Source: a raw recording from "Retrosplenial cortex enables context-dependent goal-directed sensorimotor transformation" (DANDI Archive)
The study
Thirsty head-fixed mice lick for water within 1 s of a 3 ms deflection of one whisker, rewarded only in one of two background noises, which alternate every 20 trials; licking after a 10 ms tone is always rewarded. The authors ask how context changes the flow of cortical activity from sensation to movement.

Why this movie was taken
One of many recordings, not chosen for what it shows. Awake male, widefield view of left dorsal cortex through the skull; single cells are not resolved. GCaMP6f in layer 2/3 excitatory neurons (line inferred; the file says GFP): brighter means more population calcium, but blood volume also alters brightness. One dF/F panel, -1.5% black to +5.6% white, relative to each pixel's 25th percentile in the clip; no haemodynamic, motion or bleaching correction. 200 frames, 0.15 s apart (15 raw frames averaged), 0-29.85 s. Pixels 27.8 µm, enlarged 2x. Anterior right, lateral up, midline at bottom; top right corner outside brain. Brown noise (whisker rewarded): 2.9 s whisker, lick ~3.4 s, water; 10.5 s no-stimulus trial, no lick response; 18.5 s tone, lick ~19.1 s, water. Other movements not listed. Approximate atlas positions (x,y %): whisker S1 (36,42), whisker S2 (34,26), auditory (26,18), tongue/jaw S1 (61,41), tongue/jaw M1 (74,52), anterolateral motor (80,66), whisker M1/M2 (70,81), retrosplenial (43,90).

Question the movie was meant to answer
Where and when does brightness change, if at all, around the whisker, no-stimulus and tone trials and the licks?

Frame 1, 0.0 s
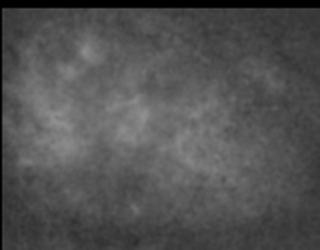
Layer 2/3 excitatory neurons across the left dorsal cortex of an awake, thirsty mouse report their pooled calcium through GCaMP6f, mixed here with uncorrected blood-volume changes. Normally, a whisker deflection sends a volley through brainstem and thalamus to whisker S1 and S2, and a tone reaches auditory cortex. From there, activity can spread to whisker and anterolateral motor cortex and, if the mouse licks, to tongue and jaw areas, which also receive feedback from the movement. The experiment asks how context gates that path; in this clip brown noise makes the whisker rewarded, so the first deflection, at 2.9 s, should be worth a lick.

Before any listed stimulus, the cortex is in a modest, patchy ongoing state rather than silent. Signal is slightly raised near auditory cortex, in posterior cortex (probably visual areas), around the medial side of whisker S1, and in a band medial to tongue/jaw S1, probably limb cortex. Retrosplenial cortex and much of frontal motor cortex are lower. Spontaneous activity, arousal or small unlisted movements could produce this pattern. The thin, bright line in whisker S1 looks more like a vessel than neural activity. One frame cannot show whether these patches are rising or fading.

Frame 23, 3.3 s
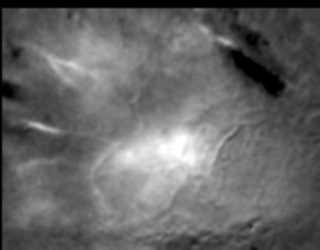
About 0.4 s after the whisker deflection and just before the detected lick, layer 2/3 populations are strongly active in cortex medial to tongue/jaw S1, probably limb sensorimotor cortex. The first change is elsewhere: at 3.0 s signal rises weakly near auditory cortex and whisker S2 and in a patch beside whisker S1, while medial cortex is still low. By 3.2 s whisker S1 is up by about 1%, but the medial rise is already larger, and by 3.3 s it dominates.

That order fits whisker input followed by movement or lick preparation; in a similar task whisker S1 responds first, then S2 (PMC8285666). It is weak evidence here. Displaced vessel edges also begin at 3.0 s, showing that the brain shifts, and a calcium-insensitive mouse brightens diffusely by about 1% as it starts to lick. Anterolateral dark bands are likewise displacement, not neural suppression.

Before the deflection, spontaneous activity peaks at 0.3 s in medial cortex and near whisker S2, spreads across frontal cortex by 0.6 s and subsides by 1.1 s, when near-auditory cortex is briefly active. A weaker medial rise at 2.3 s fades to a low state by 2.7 s, so this region can also activate without a listed stimulus.

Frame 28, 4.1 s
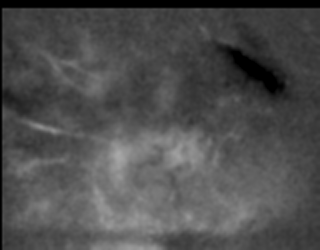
Around the detected lick, at about 3.4 s, layer 2/3 activity in the medial sensorimotor focus peaks and then collapses. Its core reaches the top of the display range at 3.5-3.8 s, so its true peak is hidden, while signal spreads more weakly toward tongue/jaw S1 and frontal motor cortex. The focus shrinks by 3.9 s and leaves only a faint patch at 4.1 s. The smaller rise near auditory cortex and whisker S2 fades earlier, mostly by 3.6 s.

Many vessel edges stay displaced until 3.9 s, and the anterolateral band is still displaced at 4.1 s when the focus has almost gone, so a falling calcium signal explains the decline better than movement. A fall within about half a second fits GCaMP6f decay after firing drops, and is fast for blood volume alone. A calcium-insensitive mouse licking in the same task shows no such focus, but its frontal and midline cortex brightens broadly by 3-4%; the frontal spread and slower midline rise here may therefore not be calcium.

The activity probably mixes limb or postural movement, its sensory feedback and licking. Tongue/jaw areas show no separate focus, even though the mouse should be taking water.

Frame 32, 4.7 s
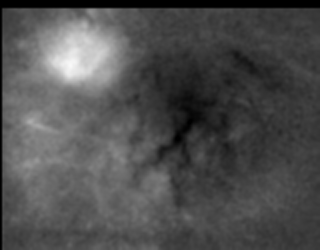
Layer 2/3 populations in or near auditory cortex become strongly active although no tone is listed, with a weak rise at 4.2-4.5 s and an abrupt jump at 4.7 s. This broad, smooth focus brightens as the anterolateral displacement band fades, so brain motion is an unlikely cause. The mouse may be hearing an unlisted sound, perhaps from licking or the apparatus, but spontaneous activity is possible. A valve click at the 3.4 s lick would be too early.

Medial sensorimotor cortex reactivates briefly: its signal rises at 4.2 s, concentrates further medially at 4.3 s, then fades by 4.7 s, probably reflecting continuing body movement.

Around tongue/jaw S1, a growing branched dark tree within a diffuse dark area suggests dilating vessels about a second after the earlier activity. Such absorption can mask calcium, so it is not evidence that neurons fell silent.

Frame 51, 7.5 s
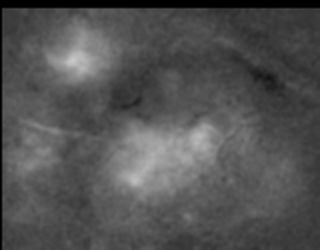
Near-auditory layer 2/3 populations fire in two pulses: the first peaks at 4.8 s and sags by 5.1 s, then a second jumps back to the same strength at 5.3 s and fades by 5.9 s. The cortex is nearly still, so a repeated sound or a renewed movement or arousal signal is likelier than brain motion, though nothing is listed.

Without a listed stimulus, medial and near-auditory cortex become active together again at 7.4 s. A compact posterior medial spot, probably hindlimb or trunk cortex, leads at 7.2 s, and the medial territory then shows two local peaks. Anterolateral displacement becomes clear only at 7.5 s, so this activity precedes or begins the visible movement and is not produced by it.

Between these events, a small focus in or near whisker S1 appears at 5.1 s, weakens, and returns at 6.5-7.0 s. More posterior cortex stays raised from about 4.8 s and peaks at 6.3 s. Whisking or whisker contact could drive the focus, but no whisker movement is recorded here.

The dark branched tree deepens and extends medially by 5.1 s, then largely clears by 6.6 s. This slow course, about 1.5 s behind the medial calcium peak, strengthens the blood-volume explanation.

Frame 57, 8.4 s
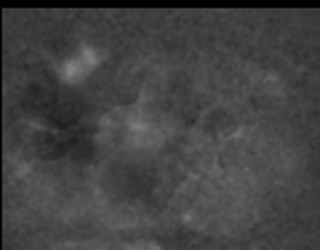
The medial sensorimotor response ends within about half a second: layer 2/3 signal falls sharply from 7.5 s and has largely gone by 8.0 s, with the posterior peak fading before the anterior one. Anterolateral displacement edges clear over the same period, so the movement was probably brief. The decline resembles that after the 3.4 s lick and fits GCaMP6f decay once firing drops.

As it falls, frontal and tongue/jaw territories carry a weak, diffuse signal at 7.8-8.0 s, too faint to establish propagation. Activity near auditory cortex shrinks to a compact, two-lobed focus that persists through 8.2 s and weakens by 8.4 s, so it outlasts the medial response and may have a partly separate drive.

Cortex posterior to whisker S1 darkens abruptly at 7.8 s and stays dark, as does the former posterior medial peak from 8.0 s. Reduced firing and increased blood volume could both contribute. A weak rise at the medial edge of whisker S1 at 8.4 s has no listed stimulus.

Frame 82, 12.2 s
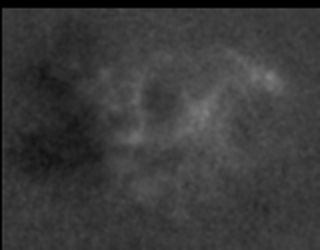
The no-stimulus trial at 10.5 s falls within shifting spontaneous activity. Medial sensorimotor cortex surges modestly at 8.6-8.7 s as vessel edges shift, with a compact spot beside whisker S1, so the mouse probably moved. Posterior cortex, probably visual, brightens at 9.0 s where it had been dark. A broader rise across medial cortex and whisker S1 follows at 9.3-9.5 s, posterior cortex again at 9.8-9.9 s, then two medial foci at 10.2 s.

Posterior populations rise once more at 10.5-10.7 s, just as the no-stimulus trial starts. Because they did the same at 9.0 and 9.8 s, coincidence is likely. Near-auditory activity follows from 10.8 s and peaks at 11.1 s as the posterior signal fades, although no tone is listed. It largely fades by 11.6 s, when activity around tongue/jaw S1 extends medially into an oblique band. By 12.2 s only a weak focus remains around tongue/jaw S1. No lick response was scored, so this may reflect other orofacial movement or spontaneous activity. The bright lateral frontal strip lies on the displacement edge and is probably brain position.

Posterior cortex is darkest at 12.2 s, about 1.5 s after its activity; delayed blood volume is plausible, but reduced firing could add.

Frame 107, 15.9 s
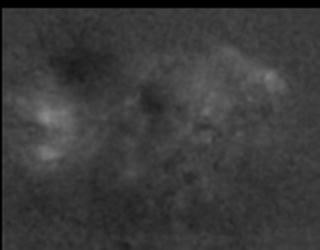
Without any listed stimulus, layer 2/3 populations in different territories take turns being active, each for under about a second. A near-auditory focus at 12.5-12.8 s gives way to a brief posterior rise at 13.2 s, then whisker S1 and the area around tongue/jaw S1 brighten from 13.4 to 13.7 s. At 14.0 s medial sensorimotor cortex, probably limb and trunk, jumps to the strongest activity of this interval and is mostly gone by 14.4 s. Posterior cortex, probably visual, peaks at 14.7 s. The brain is nearly still throughout, so displacement does not explain these foci. This looks like ongoing spontaneous activity, perhaps with small whisker or body movements; the order alone does not show that one territory drives the next.

Posterior activity weakens by 15.5 s and sharpens into two foci by 15.9 s, perhaps separate visual areas. Diffuse signal persists around tongue/jaw S1. The lateral frontal strip stays bright while other activity changes and lies along the displacement edge, so a small offset in brain position explains it better than orofacial activity.

Auditory cortex turns dark from 14.4 s, nearly 2 s after its activity. Delayed blood volume fits, but lower firing may contribute.

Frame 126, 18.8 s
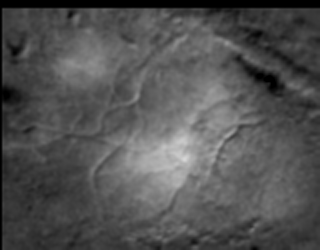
About 0.3 s after the rewarded tone and just before the detected lick, layer 2/3 populations are active near auditory cortex and, more strongly, in medial sensorimotor cortex, probably limb and trunk. Auditory cortex responds first: dark at 18.3-18.5 s, it jumps by about 2% at 18.6 s, in the first frame after the tone, with only a diffuse rise of about 1% elsewhere and no displaced vessel edges. This is the clearest stimulus-locked response in the clip, although similar activity has appeared without a tone. By 18.8 s medial cortex overtakes it and vessel edges across the whole field show that the mouse is moving. The medial rise recalls 3.3 s, so whisker and tone trials probably share a movement or lick-preparation component; the faint frontal rise is uncertain.

Earlier, a broad spontaneous rise in sensorimotor cortex at 16.7 s is followed at 17.0-17.3 s by a weak near-auditory focus, and both subside by about 17.4 s. Posterior cortex darkens along vessel-like streaks, about 1 s after its activity, as delayed blood volume would. The lateral frontal strip stays unchanged through 18.5 s, as expected of brain position.

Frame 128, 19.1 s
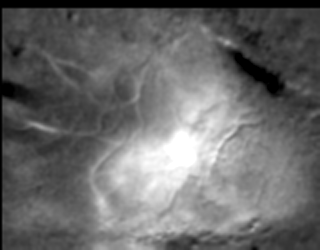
Layer 2/3 populations in medial sensorimotor cortex surge as the mouse reaches the detected lick. The focus intensifies sharply by 18.9 s, then broadens by 19.1 s posteromedially and laterally into tongue/jaw S1, with a weaker, diffuse rise across frontal motor cortex. Its core reaches the top of the display range, so its true peak is hidden. Unlike at the first lick, tongue/jaw S1 clearly takes part, but as an extension of the medial focus; licking drive, its sensory feedback and body movement could all contribute.

The activity near auditory cortex weakens at 18.9 s and is hard to make out by 19.1 s while the sensorimotor response grows. That order fits a brief tone response giving way to movement-related activity, but does not show that one drives the other. Whisker S1 stays comparatively low.

Anterolateral and posterior vessel edges strengthen, so the brain is displaced further, probably by stronger movement. Displacement could account for the narrow streaks and the patches beside the midline. Frontal and midline cortex also brightens in a calcium-insensitive mouse around its lick, so those parts are uncertain; the focal sensorimotor surge is not matched there.

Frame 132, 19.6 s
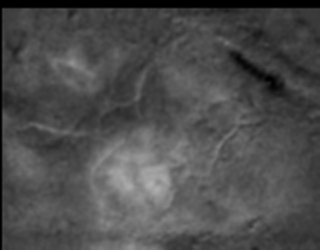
Layer 2/3 activity in sensorimotor cortex peaks just after the detected lick and then collapses. The saturated medial core expands posteriorly by 19.2 s and holds through 19.4 s, with tongue/jaw S1 and, less certainly, frontal motor cortex joining in. By 19.5 s the tongue/jaw and frontal signals have roughly halved, and by 19.6 s only two weak posteromedial foci remain, probably in limb or trunk cortex.

So fast a fall fits firing dropping and GCaMP6f decaying, as after the first lick; rising blood volume may hasten it. Displacement does not track the response: the anterolateral dark band weakens at the peak and is dark again as the signal falls. The mouse should now be drinking, yet tongue/jaw S1 shows no sustained signal. The surge may therefore reflect movement onset, including posture, more than sustained licking, unless blood absorption is already masking orofacial activity.

A small near-auditory patch is visible from 19.4 to 19.6 s, but it coincides with displaced vessel edges and is tentative.

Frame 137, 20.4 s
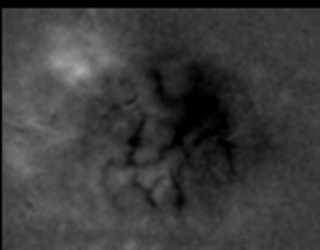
Blood supply is probably now catching up with the lick-related activity. Around tongue/jaw S1, a dark patch appears by 19.8 s, then deepens and branches medially until a vessel tree is sharply drawn at 20.4 s, about 1 s after the sensorimotor peak. It repeats the pattern after the first lick, and the displacement band is absent at 20.4 s, so dilating vessels absorbing more light explain it better than brain motion. A calcium-insensitive mouse in the same task also grows a branched dark tree within about 2 s of its lick. The darkening starts beside tongue/jaw S1 after rewarded licks in other recordings of this mouse too, so vessel layout may help set where it begins. It can hide drinking-related activity there.

Medial sensorimotor populations fade unevenly, with a brief return at 20.3 s. Near-auditory populations almost fall silent by 20.0 s, then jump at 20.1 s and stay bright after a momentary displacement clears. A similar jump followed the first lick, so drinking or apparatus sounds are plausible, but the unrewarded 11 s event keeps internal drive possible.

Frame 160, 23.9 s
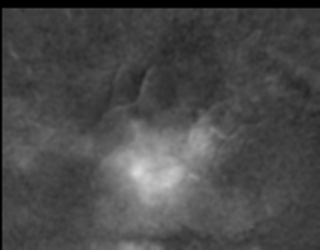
The blood-volume response to the rewarded lick spreads, then clears. By 21.0 s darkening covers the medial sensorimotor territory, about 1.5 s after its calcium peak, and reaches cortex near auditory and whisker S2. Its core sits at the bottom of the display range from about 20.9 to 21.6 s, so its depth is hidden. By 21.6 s nearly all dorsal cortex except the frontal and midline margins is dark, leaving a small brighter island in or near whisker S1, which had taken little part. Territories active around the lick thus darken later, as delayed vessel dilation would, although the final darkness reaches beyond them. A calcium-insensitive mouse shows the same broad darkening about 2 s after its lick. Most has cleared by 22.2 s, quickly enough that renewed firing may contribute.

Posterior, probably visual, populations reactivate from 22.4 s and near-auditory populations peak at 22.8 s; by 23.3 s whisker S1 and two small medial foci join. Vessel edges shift at 23.7 s and at 23.9 s medial sensorimotor cortex surges, extending toward tongue/jaw S1, after the auditory signal has gone. No stimulus is listed; the edges suggest another body movement, but the broad peak exceeds what displacement readily explains.

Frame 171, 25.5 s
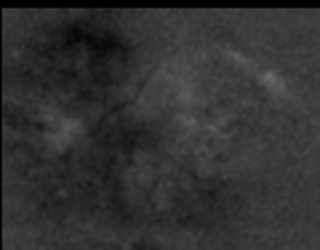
Layer 2/3 populations in medial sensorimotor cortex sustain their surge to 24.3 s, about as strong as around the listed licks in the posterior medial part. Auditory cortex joins abruptly at 24.3 s and peaks at 24.5 s, with no listed stimulus. A near-auditory jump also followed both lick-related surges, but here no lick or reward is listed. That weakens drinking or reward delivery as a necessary cause and favours movement noise or an internal movement or arousal signal, though unlisted licks are possible.

Both foci weaken together by 24.6 s. The auditory signal is gone by 25.2 s, while a compact medial focus partly recovers before fading by 25.5 s, so their drives probably separate. A small posterior focus, probably visual, remains.

Auditory cortex is darkest at 25.5 s, about 1.1 s after its activity, again fitting delayed blood volume, with reduced firing possible. The dark vessel network at 24.1 s mostly vanishes by 24.3 s, too fast for dilation; brain motion is likelier. The lateral frontal strip dims and a narrow dark line appears beside it when vessel edges shift at 24.9 s, supporting its reading as displacement.

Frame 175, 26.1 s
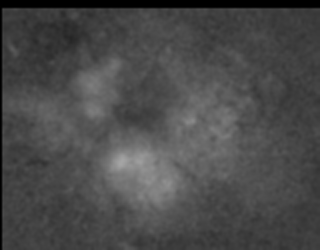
Without a listed stimulus, layer 2/3 activity sweeps from lateral to medial sensorimotor cortex in about 0.3 s. Populations around tongue/jaw S1, on its whisker S1 side, brighten first at 25.6 s. By 25.8 s the rise reaches medial cortex, probably limb and trunk, where two merged foci are bright at 25.9-26.1 s. Lateral signal also came before medial signal at 11.4-11.6 s and 13.4-14.0 s, so this order recurs, in contrast to the lick-related surges, which were strongest medially from the start. An orofacial movement may come first here, with body movement following; an unlisted lick or internally generated activity is also possible.

Vessel edges sharpen across the field only at 25.8 s, so brain motion does not explain the initial rise, and the medial foci outlast it.

A focus between auditory cortex and whisker S2 appears at 25.8 s, peaks at 25.9 s and weakens into two lobes by 26.1 s. The auditory centre is still relatively dark, so this may be S2 or association cortex rather than hearing. As tongue/jaw activity fades, a dark gap opens beside whisker S1, and posterior, probably visual, cortex begins to brighten.

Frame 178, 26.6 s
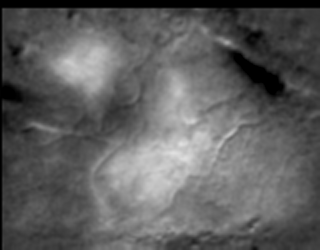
Layer 2/3 populations in auditory cortex activate first, followed by a second, broader sensorimotor surge that probably accompanies a larger body movement, with no trial listed. At 26.3 s the medial foci from the last surge have weakened markedly, the posterior one by nearly half, while a focus appears at the auditory centre, lateral to the S2-side focus seen before; that shift supports treating the two as separate areas. A posterior, probably visual, patch stays raised beside it.

Displaced vessel edges appear only at 26.4 s, so the new movement does not explain the auditory onset, although sound or arousal from the 25.8 s movement could. The order resembles the tone trial, making an unlisted sound plausible.

Sensorimotor and frontal cortex brighten diffusely at 26.4 s. By 26.6 s medial cortex and a strip between whisker and tongue/jaw S1 intensify sharply while many vessel edges hardly change, favouring calcium over displacement there; the frontal rise is less certain. In other recordings of this mouse a focus in the same lateral strip follows some rewarded licks, so an unlisted lick is possible. Whisker S1 stays comparatively low, arguing against a strong whisker-driven response.

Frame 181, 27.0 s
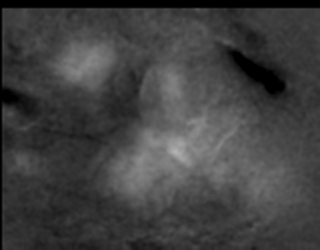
The broad sensorimotor surge ends, but its layer 2/3 populations do not all quieten together. By 26.7 s the posteromedial part and auditory cortex are already weakening, while a compact focus near the anterior end of medial cortex, probably limb cortex medial to tongue/jaw S1, peaks together with frontal cortex near the anterolateral motor area. All then fade through 27.0 s, with the compact focus staying brightest. This may reflect successive parts of one movement, though which body part moves is unknown.

Most vessel edges soften abruptly at 26.9 s, probably as the movement ends, although the anterolateral dark band remains, so the brain is still displaced. The broad frontal patch outlasts those edges, but frontal cortex in a calcium-insensitive mouse also stays bright after the edges fade, so this does not establish a calcium response there. The gradual decline of the medial focus fits GCaMP6f decay as firing drops.

Auditory cortex falls to about half its peak by 27.0 s and remains a distinct focus. Cortex in or near whisker S1 stays dark, consistent with delayed blood volume, low firing or both.

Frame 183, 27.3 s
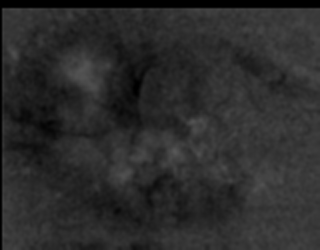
Sensorimotor and frontal layer 2/3 populations are shutting down as the movement ends. Most of the broad posteromedial and frontal signal fades between 27.0 and 27.2 s while the anterolateral displacement band stays strong, so brain motion does not explain that decline; falling firing with GCaMP6f decay does, perhaps hastened by rising blood volume. By 27.3 s the band has almost cleared, so the mouse has probably come to rest.

The compact medial focus stays sharp through 27.2 s, then breaks into faint patches as the brain settles. Displacement may therefore have sharpened or prolonged it, which weakens the earlier reading of successive parts of one movement.

Auditory cortex again outlasts sensorimotor cortex, but its focus has shrunk toward its medial side. Darkening deepens beside whisker S1, in posterior cortex and medial to the former surge. About 0.7 s after that surge's steep rise, early vessel dilation is plausible, though reduced firing may add.

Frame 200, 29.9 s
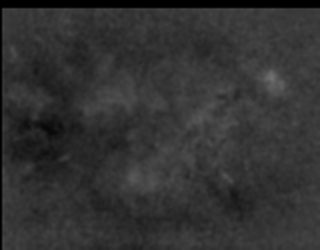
With the mouse probably at rest, blood volume catches up with the last surge while posterior, probably visual, layer 2/3 populations become active. By 27.8 s darkness covers sensorimotor cortex, with a branched vessel tree medially, about 1.2 s after the 26.6 s surge. It retreats anteromedially and mostly clears by 29.4 s, as vessel dilation and recovery would. Auditory cortex darkens in turn, deepest at 28.9 s.

The posterior response starts as a small focus at 28.2 s, broadens by 28.5 s, sharpens at its anterior border by 28.9 s, perhaps where visual areas end, and persists at 29.4 s. It collapses to dark by 29.9 s, fitting falling calcium plus rising blood volume. With no visual stimulus listed, it is probably spontaneous. A weak focus between whisker and tongue/jaw S1 at 28.2 s soon fades.

The lateral frontal strip stays bright throughout, as it often does when the brain is still, so displacement from baseline remains likelier than calcium. The clip ends with weak, patchy activity and no listed trial.

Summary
Layer 2/3 excitatory populations report pooled calcium here through GCaMP6f, mixed with blood volume and brain motion. Without any listed stimulus, activity keeps moving between posterior (probably visual), near-auditory and medial sensorimotor cortex, the last probably limb and trunk. Posterior cortex is raised at 0.0 s, a near-auditory focus is isolated at 8.4 s, and medial foci are active at 26.1 s.

Both rewarded trials add a strong medial sensorimotor surge. It starts at 3.2 s, has a saturated core at 3.5-3.8 s and is nearly gone by 4.1 s, with a brief return at 4.3 s. After the tone it dominates from 18.8 s, extends into tongue/jaw S1 at 19.1 s, holds to 19.4 s and collapses by 19.6 s. Displaced vessel edges show that the mouse moves at these times. Surges at 7.4, 24.0-24.3 and 26.6 s have no listed trial.

Darkening follows many active territories by about 1-2 s. A calcium-insensitive mouse also darkens after its lick, which supports delayed vessel dilation. The clip ends in weak, patchy activity at 29.9 s.

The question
The movie answers it partly. Around the whisker trial, signal first rises weakly near auditory cortex, whisker S2 and whisker S1 (3.0 s), then mainly in medial sensorimotor cortex (3.2-3.9 s). The whisker S1 rise is about 1%, no larger than diffuse brightening in the calcium-insensitive mouse, and brain displacement begins in the same frame. The 10.5 s no-stimulus trial brings no attributable change: a posterior rise at 10.5-10.7 s and near-auditory activity at 10.8-11.4 s resemble other spontaneous events. After the tone, auditory cortex jumps from dark to bright at 18.6 s, before any visible displacement, and weakens as sensorimotor cortex surges (18.8-19.4 s) around the 19.1 s lick. Frontal and midline brightening at the licks may not be calcium: the calcium-insensitive mouse shows it too, and midline and frontal intrinsic signals are known from a related task (PMC8285666). One trial of each type, unlisted movements and displacement prevent separating sensation, licking and posture. With only one noise context, gating is untested.

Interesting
1. Near-auditory cortex activates without a listed tone (4.7 and again 5.3, 7.4, 11.1, 20.1, 22.8, 24.4, 26.3 s), sometimes near movement, and can outlast sensorimotor activity (8.4 s). In other recordings of this mouse rewarded licks are followed by weaker near-auditory signals, so reward alone does not explain the jumps. It may hear self-made or apparatus sounds, or receive movement signals, as layer 2/3 auditory neurons do at running onset (PMC11810104). The events are clear; the cause is not. Test with a microphone, face video and masking or silencing of auditory input.

2. Sensorimotor surges end within about half a second although drinking should continue, so they may mark movement onset and posture more than sustained licking. Confidence is low: vessel darkening may hide later tongue/jaw activity, and in two other recordings of this mouse a lateral focus beside tongue/jaw S1 stays bright, or brightens, after a rewarded lick as medial activity declines. Test with tongue and limb tracking and haemodynamic correction.

3. At 25.6-25.9 s activity runs from near tongue/jaw S1 to medial cortex, and lateral signal also precedes medial signal at 11.4-11.6 and 13.4-14.0 s, whereas the lick-related surges are strongest medially from the start. The order may reflect which body part moves first. With three weak events, confidence is low. Test by aligning many motion-corrected events to body-part onsets.

